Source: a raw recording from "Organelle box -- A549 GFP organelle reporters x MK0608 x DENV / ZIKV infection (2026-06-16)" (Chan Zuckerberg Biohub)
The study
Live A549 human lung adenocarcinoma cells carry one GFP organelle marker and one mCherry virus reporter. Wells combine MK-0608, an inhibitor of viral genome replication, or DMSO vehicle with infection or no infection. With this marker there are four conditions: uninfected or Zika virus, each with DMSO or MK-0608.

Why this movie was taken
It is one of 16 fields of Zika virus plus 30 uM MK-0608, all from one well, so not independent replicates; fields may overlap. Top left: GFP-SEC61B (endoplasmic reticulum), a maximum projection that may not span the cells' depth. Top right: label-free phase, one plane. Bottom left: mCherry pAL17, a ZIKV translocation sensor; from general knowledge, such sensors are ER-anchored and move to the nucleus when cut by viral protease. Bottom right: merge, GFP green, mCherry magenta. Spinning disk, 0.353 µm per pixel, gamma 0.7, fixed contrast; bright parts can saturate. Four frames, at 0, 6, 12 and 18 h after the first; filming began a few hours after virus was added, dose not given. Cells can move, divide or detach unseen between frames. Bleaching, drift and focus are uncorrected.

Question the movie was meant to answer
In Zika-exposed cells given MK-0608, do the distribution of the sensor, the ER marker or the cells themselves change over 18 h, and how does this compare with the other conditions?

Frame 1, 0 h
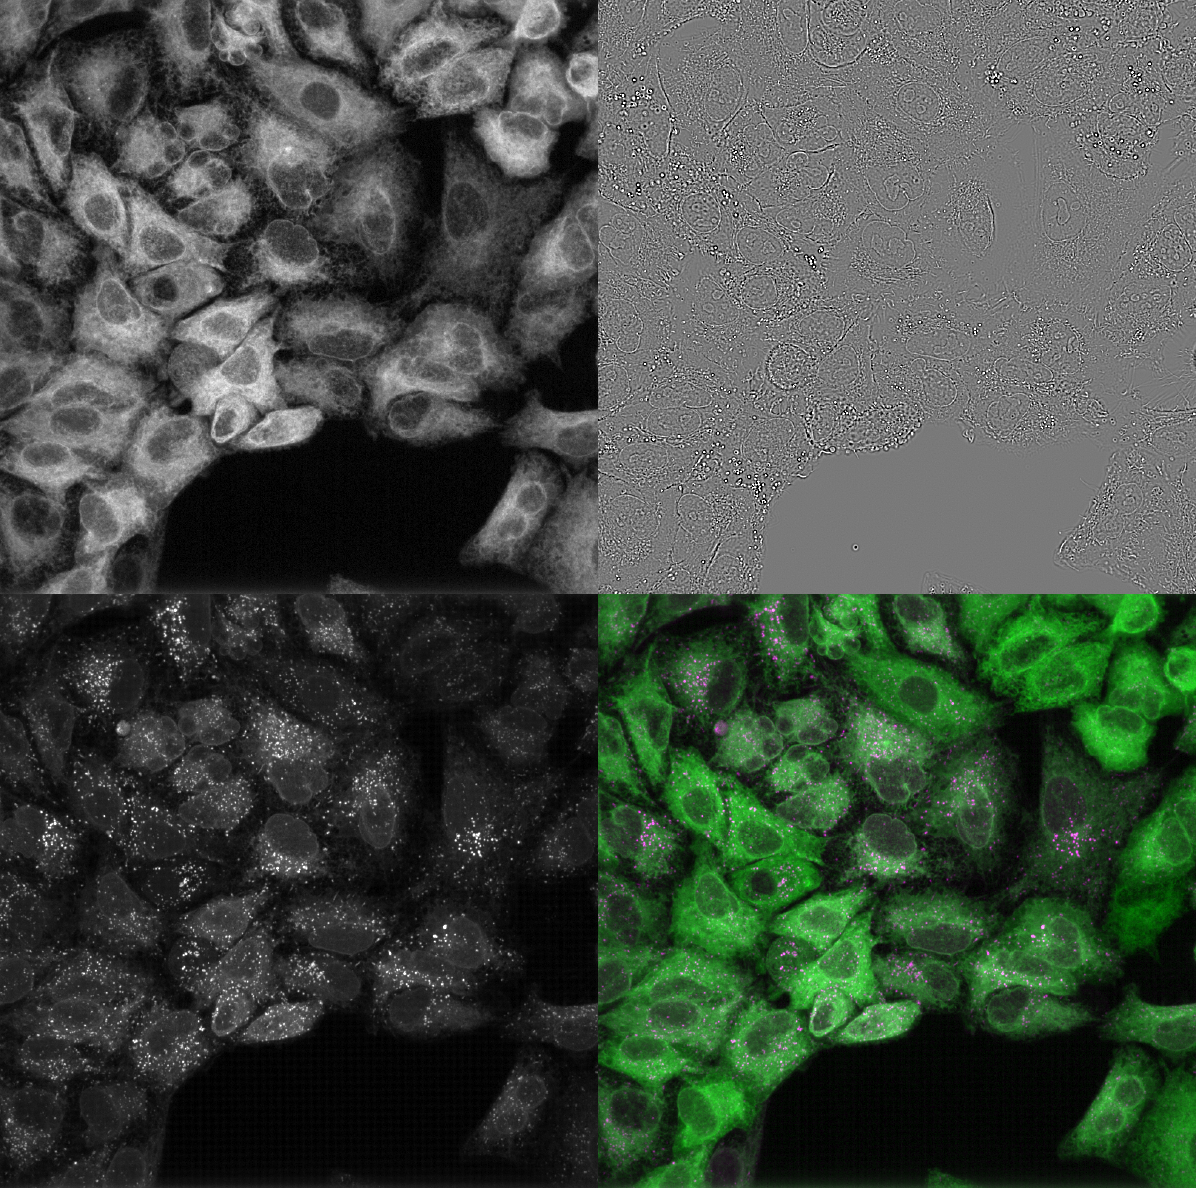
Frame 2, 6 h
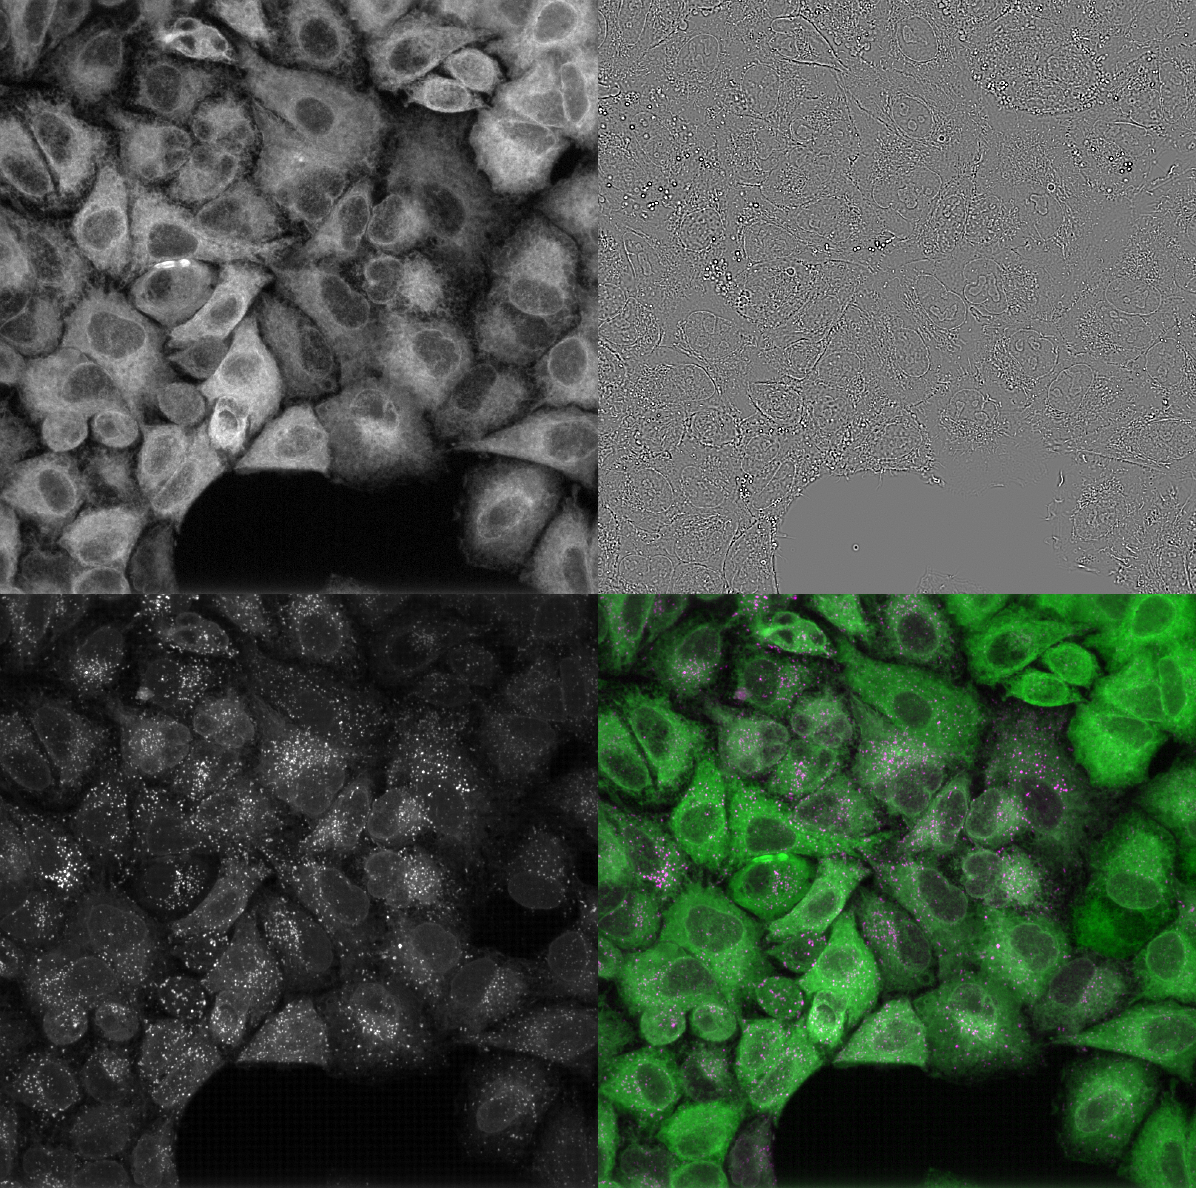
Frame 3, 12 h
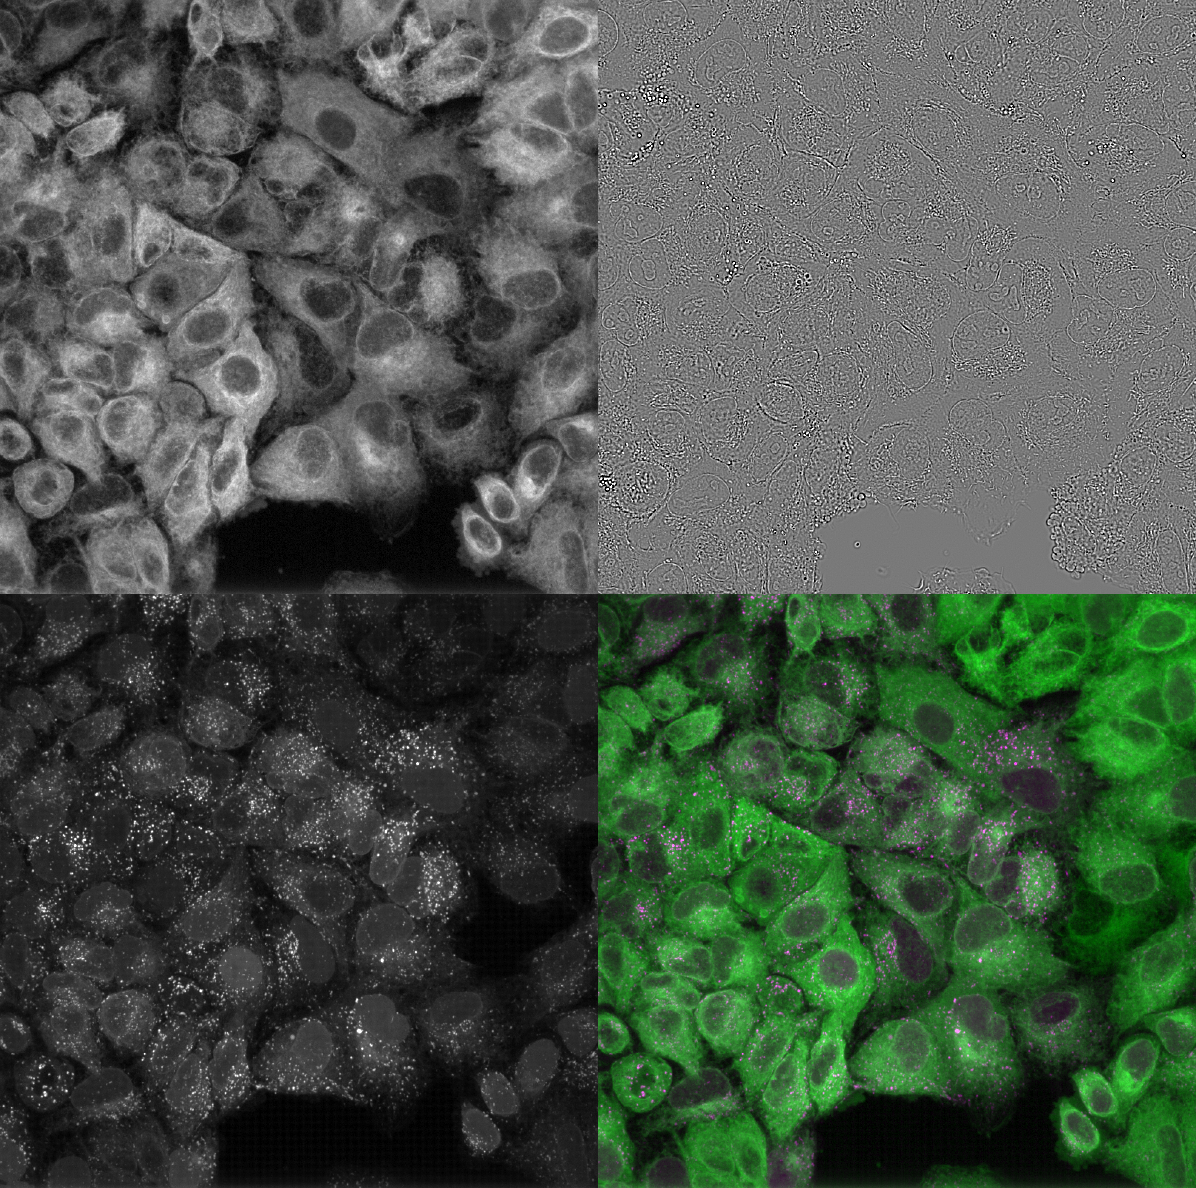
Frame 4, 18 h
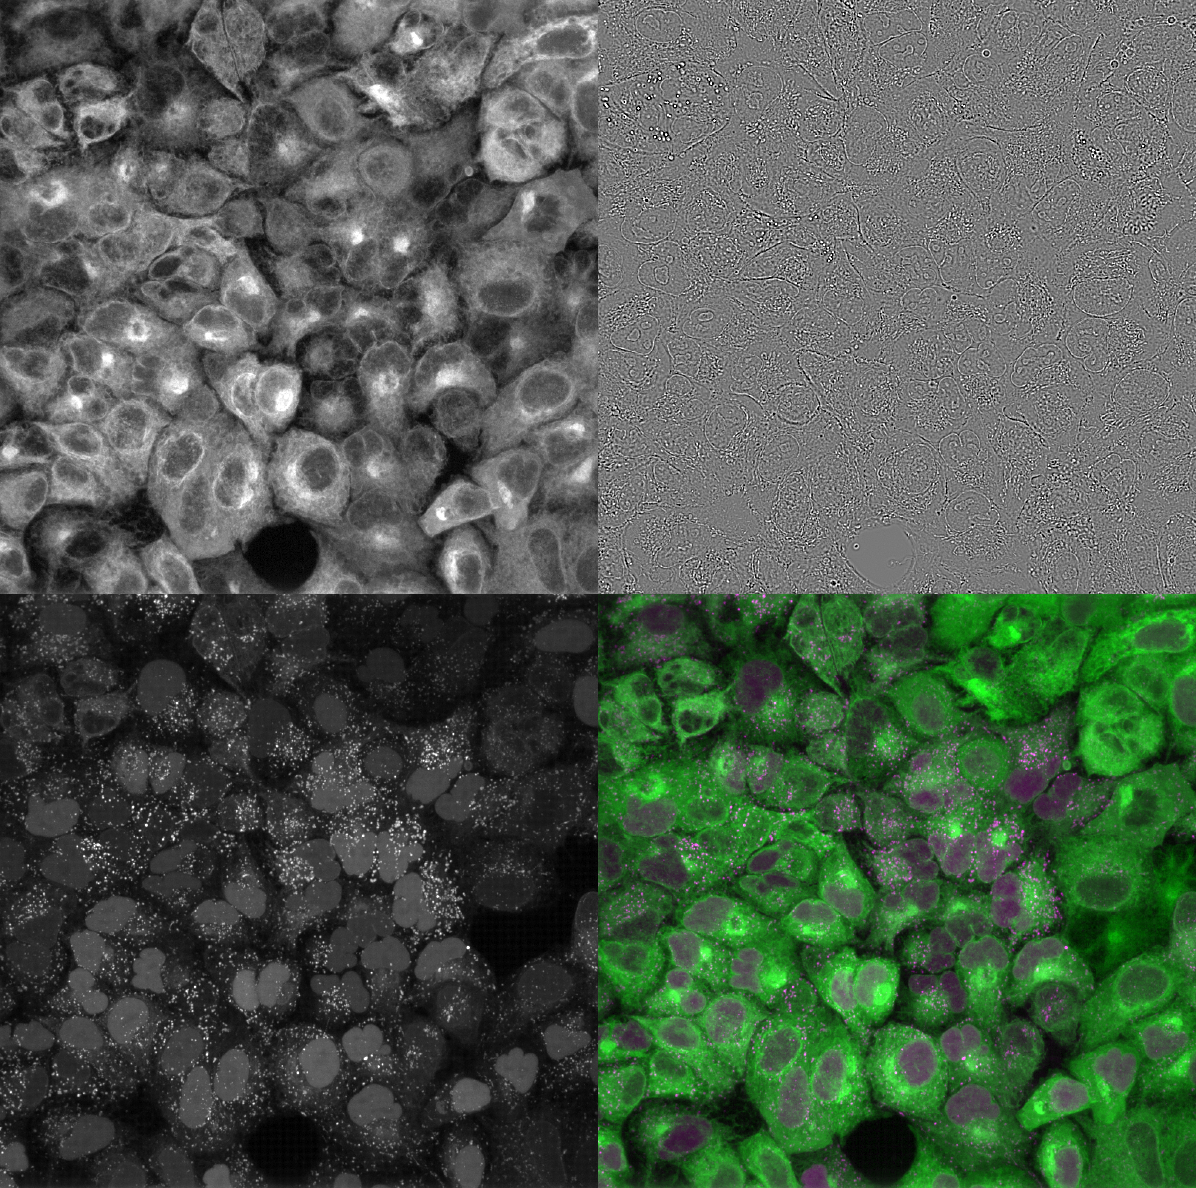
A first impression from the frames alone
Zika sensor cleavage breaks through MK-0608 late and almost sheet-wide, not as a spreading focus. Clearly filled nuclei number about 0, 0, 6 and 39 over the four frames. The newly filled nuclei at 18 h lie throughout the sensor-expressing sheet and do not visibly ring the few early ones. Complete polymerase block should hold protease near first-translation level. Spread from a few escapees should give patches. A delayed, near-synchronous rise fits many cells infected at the start and slowed together (inference): protease slowly crosses a cleavage threshold, or active drug triphosphate declines. A second virus round is also possible, because 6 h sampling cannot separate it. The second field of the well followed the same course, but both fields come from one well.

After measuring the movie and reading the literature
Antiviral delays Zika protease signal, without blocking it
At this dose the antiviral MK-0608 did not stop Zika in these lung cells: the glowing sign of viral protease still appeared in 59 of 84 measured nuclei by 18 h, roughly 8-9 hours later than in an undrugged well, though whether it spread from the first few cells could be tested only weakly.

Two parts of the finding are not established: absence of spread, which these data test only weakly, and synchrony, which 6 h sampling cannot resolve. A third, sparing of weakly expressing cells, is wrong. The delayed rise itself is real.

The sensor sits on the ER until Zika protease cuts it and mCherry fills the nucleus (known principle). In the drug-treated field almost no nuclei are filled at 0 and 6 h, some at 12 h and most at 18 h. Nuclear excess above 1.5 occurs in 2/41, 3/58, 13/64 and 59/84 objects; above 2, in 1/41, 1/58, 2/64 and 43/84. The other opened field of the same well reaches 36/64, though with more false detections at the start (6/41). Three uninfected fields, two with drug, stay at 1/52, 2/39 and 5/59, so infection is needed, and projection alone does not explain it.

Weak sensor does not spare cells. Dim nuclei at the upper right are filled, 8 of 12 of the low-sensor ones there, and filling is similar across sensor tertiles: 21/28, 20/28, 18/28.

Vehicle shows the same event earlier and stronger: 2/57 above 2 at 6 h, 47/67 at 12 h, 57/65 at 18 h. Interpolation puts the drug 8.2 h behind (6.5-9.2) and 9.4 h in the second field, with one well per condition. SEC61B patches appear at 18 h with drug and 12 h in vehicle, in line with known Zika ER compartments, but the automated patch count also fires in uninfected cells and at 0 h.

On spread, the main field clusters little (Moran's I 0.10, p 0.084), and cells outside a small radius of bright early nuclei are no further along. However, realistic power is only 0.1-0.6, the second field clusters (0.45), and one loose test leaves a trend. Vehicle also clusters (0.33), so this is not specific. Timing is the better argument: a similar reporter needs 8-9.5 h after infection without drug, leaving cells filled at 12 h little time to seed the field by 18 h. This is inference from another study.

The likeliest explanation is incomplete inhibition of cells infected mostly at the start (about 70%). The mechanism is untested: slow accumulation, fading drug and late addition all fit. The nearest paper, PMC4862633, shows dose-dependent, partly incomplete inhibition of Zika by this compound in Vero, although 11 uM nearly abolished antigen there. What is new is only the live single-cell time course in A549, in one well.

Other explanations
1. Drug activity falls and replication resumes in many cells: same four-frame curve, cannot be separated; about 12%.
2. Second-round or cell-to-cell infection as the main cause: against it, reporter timing in print and no rise around bright 12 h cells once excluded; for it, clustering in D4_11 and limited power of the tests; about 10%.
3. Drug added late or wrongly in this one well: not excluded, since the record states no time of addition and there is one well; about 5%.
4. Toxicity or spontaneous leakage: 2 uninfected MK-0608 fields stay flat (>2 in 0/39 and 1/59 at 18 h); about 1%.
5. Resistant escapees: expect rare patches, not 59/84; about 1%.
6. Imaging artefact. The GFP is a maximum projection and mCherry may be too; a projection can lay cytoplasm over a nucleus. It could produce some single objects, as the background rate shows, but the same processing gives 1/52, 2/39, 5/59 >1.5 in uninfected fields, and the filled nuclei are uniform with dark GFP; about 1%.

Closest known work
NEAREST: PMC4862633 (opened in passages): same compound (7DMA) and Zika in Vero; dose-dependent inhibition, incomplete in yield at 22 uM; RNA onset 10-12 h; bulk endpoints, no live single-cell sensor. LEFT AS NEW: the live time course in A549 of 30 uM drug, with a delayed rise in 59/84 nuclei and an estimated 8-9 h shift, from one well.
PMC5850402 (opened in passages): A549, Zika protease reporter moving to the nucleus, first at 8-9.5 h; no polymerase inhibitor in passages read.
PMC9640912 (opened in passages): FlavER, ER-anchored reporter, dengue in U2OS, from ~8 h, half-maximum ~14 h; no drug in passages read.
PMC10754076 (opened in passages): Zika gathers ER into perinuclear compartments; explains the SEC61B patches; other compounds.

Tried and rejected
The first detector marked uninfected cells as filled and was dropped. The first script printed nothing. Distance to early nuclei first looked like spread (-0.31, p 0.009 main; -0.36, p 0.037 D4_11). Much of it is early cells compared with themselves and weak detections, but in D4_11 the loosest early set keeps -0.24, p 0.056 after exclusion and adjustment. Many variants were tested without multiplicity correction. My claim in the first draft that SEC61B clusters require infection was too strong and is withdrawn: uninfected fields also trigger the detector. The first power test was too easy; the realistic one is weaker. A folder other8, not opened by me, behaved like Zika+DMSO; it may be C4_15, identity unverified (view refused), and is not used.

